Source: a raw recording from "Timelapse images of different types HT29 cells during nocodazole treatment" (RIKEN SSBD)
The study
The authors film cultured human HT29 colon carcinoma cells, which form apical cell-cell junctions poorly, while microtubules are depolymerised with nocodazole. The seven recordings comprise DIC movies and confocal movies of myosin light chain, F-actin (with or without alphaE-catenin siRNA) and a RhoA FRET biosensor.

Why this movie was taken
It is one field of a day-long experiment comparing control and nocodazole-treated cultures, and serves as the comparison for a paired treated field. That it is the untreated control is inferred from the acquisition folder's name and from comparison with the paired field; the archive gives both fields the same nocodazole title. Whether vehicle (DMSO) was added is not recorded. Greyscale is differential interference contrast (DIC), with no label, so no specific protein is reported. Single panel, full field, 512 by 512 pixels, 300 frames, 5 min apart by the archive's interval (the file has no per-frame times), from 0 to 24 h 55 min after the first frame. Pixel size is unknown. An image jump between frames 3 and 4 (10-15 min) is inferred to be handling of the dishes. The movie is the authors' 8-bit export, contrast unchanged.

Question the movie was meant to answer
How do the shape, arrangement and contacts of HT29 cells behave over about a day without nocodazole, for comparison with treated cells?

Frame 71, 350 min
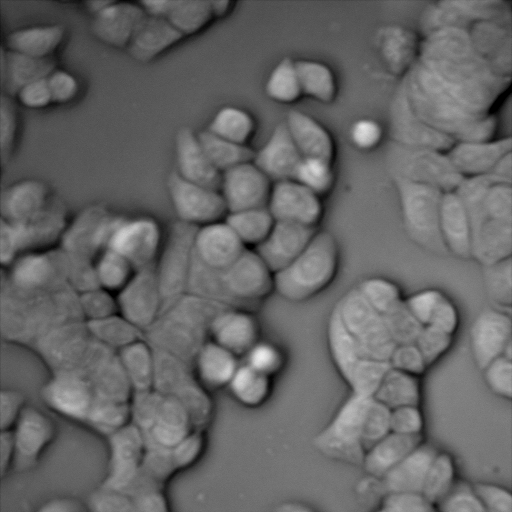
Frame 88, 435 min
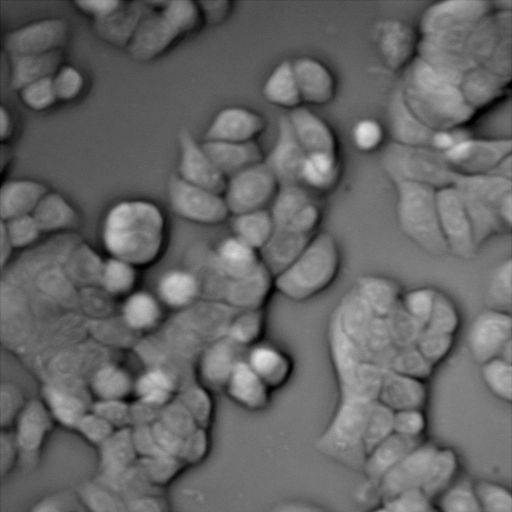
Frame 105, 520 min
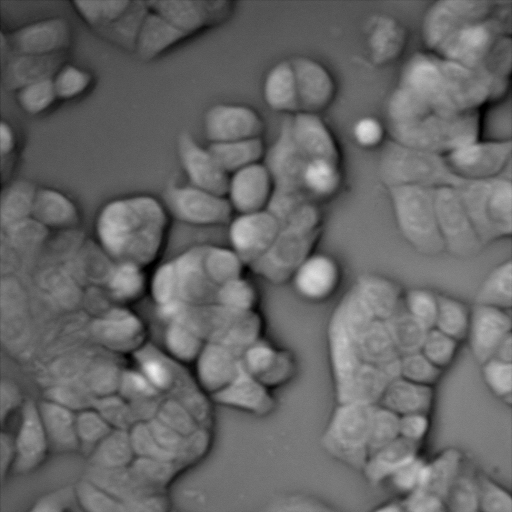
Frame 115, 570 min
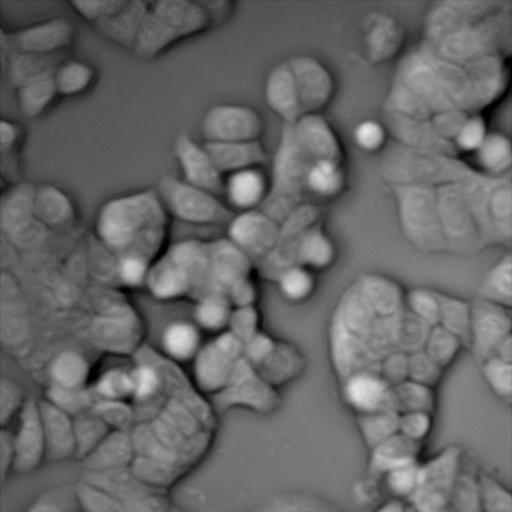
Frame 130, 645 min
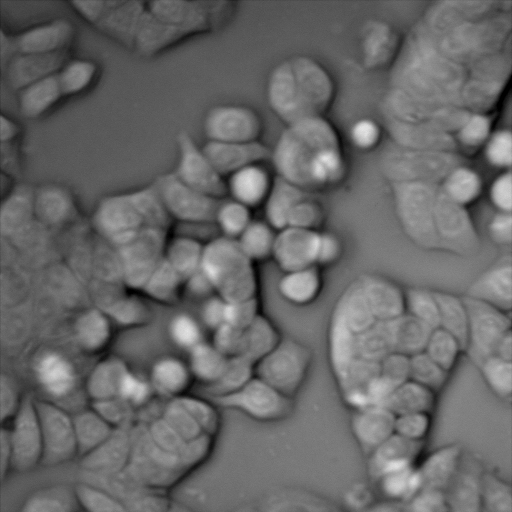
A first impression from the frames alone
One control island stays compact and smooth-edged for about 9 h, then fails within about 40 min. Seen: the ring becomes a smooth-contoured cluster by about 255 min and keeps a smooth outer edge until 790 min while it widens and joins its right neighbour. By 810 min one cell is out and another is doming, and both are balls by 830 min. This matters for the control question because the compaction is reversible but not brief. Inference: a slow load or ageing of contacts with sudden yielding, or a mitotic trigger at the margin, would give this asymmetry between long stability and fast failure.

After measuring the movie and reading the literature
Dividing cells open a long-smooth cell island edge
One clump of untreated colon cancer cells kept a smooth outer edge for hours and then opened within minutes as two neighbouring cells rounded up, at least one of which then divided, so ordinary cell division explains the break better than worn-out contacts.

Not testable here: whether the two cells were mitotic when they rounded (no DNA label), and whether contacts were under load. Not counted: edge openings in all islands. The account rests on one island in the control and one matching event in the nocodazole field.

Untreated HT29 islands hold together loosely, and cells that divide lift out of the layer and come back. The question is whether this island opened because contacts aged or because cells rounded to divide.

The sudden step is real. The left margin stayed nearly straight up to frame 160 (795 min; tortuosity 1.05-1.07) and broke within two frames (1.34 at 162). Focus and drift do not explain it, the movie is full-field with no projection or averaging reported, and excerpting cannot make it, since every 5-min frame was viewed. The 8-bit export has almost no saturation. DIC brightness does not measure height, so doming is inferred from shape.

The description needed correction. A waist persisted at 255 min, so the failing segment was smooth for about 7 h, not 9. A lower-left edge cell also balled up at 535 min and was back in a smooth edge by about 665 min. Thus 1 of 2 edge roundings in this island opened it: rounding is not sufficient.

The opening starts one row inside: a second-row cell withdraws, leaving a dark crescent at frames 159-160; then the curved margin cell lets go at both ends and balls up. The margin ball clearly splits 95 min later. The inner ball shows a midline cleft, but its two daughters cannot be told from its neighbour's. Among 13 other flat-to-ball cells followed, 7 clearly split, 3 probably and 3 were unclear.

So division is the better explanation, with passive recoil of the margin cell a live contributor. The first reader had named a mitotic trigger as one option, hence partly supported. Against it stand the healed earlier rounding and a slowly darkening hole inside the island, which leave some room for local weakening.

The nocodazole field shows a matching event: an edge cell rounds in about 20 min, leaves a slot, and a neighbour follows.

The source paper already says cells in nocodazole stay firmly adherent unless they enter the mitotic cycle. MDCK studies report mitotic cells leaving confinement and returning, and straining neighbour contacts. The kind of behaviour is known.

A possible lead is that neighbours round in succession; the test was mixed across six settings and unchecked by eye. A DNA-labelled movie with lineage tracking would decide it: no excess among non-sister neighbours would refute it.

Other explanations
1. Slow load or contact ageing with sudden yielding, mitosis incidental: about 10%. For: step after hours of stability; interior hole near x~385, y~425 darkened (minimum 66 at frame 130 to 15 at 157); an earlier edge rounding did not open the island. Against: the released margin cell divides 95 min later; the margin outline does not loosen first; the hole is some 40-50 px from the crescent and eased as the edge opened.

2. Mixed, overlapping the main explanation, about 25% as a contribution: the inner cell rounds and withdraws, the curved margin cell recoils passively and divides later. For: order inner then margin; release in one to two frames. Against: nothing decisive; DIC cannot tell passive from mitotic rounding at onset, and PMC10165398 reports the two follow similar paths.

3. Death or extrusion: <3%. The margin cell splits and the bodies join the cluster.

4. Focus, drift or editing artefact: <2%.

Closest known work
Nearest: PMC5705652 (opened, partly read). Same: HT29 cells, same dataset; mitotic rounding ends the adhesive state. Differs: stated for nocodazole, without edge timing or control islands. 

PMC4696517 (opened, passages). Same: epithelial (MDCK) cells leave confinement to divide and daughters return. Differs: micropillars, no island edge.

PMC11744050 (opened, passages). Same: mitotic cells strain contacts with neighbours and leaks occur (it also cites Monster 2021 on gaps; that paper was not found or opened). Differs: confluent MDCK sheet, small leaks.

PMC10165398 (opened, passages): HeLa rounding in mitosis or after forced detachment looks alike over about 15 min. Bears on the passive-recoil rival.

PMC7132200 (abstract only): E-cadherin lowered in mitotic rounding in fly epithelium.

Left as new: only the description of one edge opening, inner cell first, in an untreated HT29 island.

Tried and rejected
First margin trace (first strong gradient per row) jumped to wrong edges and showed no step at the break; discarded because overlays showed it missing the margin. First blob tracker picked up flat cells. Second tracker used only to choose events to view, since it also catches daughters and floating balls. Wide fixed-position crops narrowed my earlier claim: 7 of 13 followed roundings clearly split, 3 probably, 3 unclear, and the inner cell's division fell from shown to probable. Clustering test kept as a lead only. Not done: compact lifetimes for all islands, count of all edge openings, lineage of the two cells.

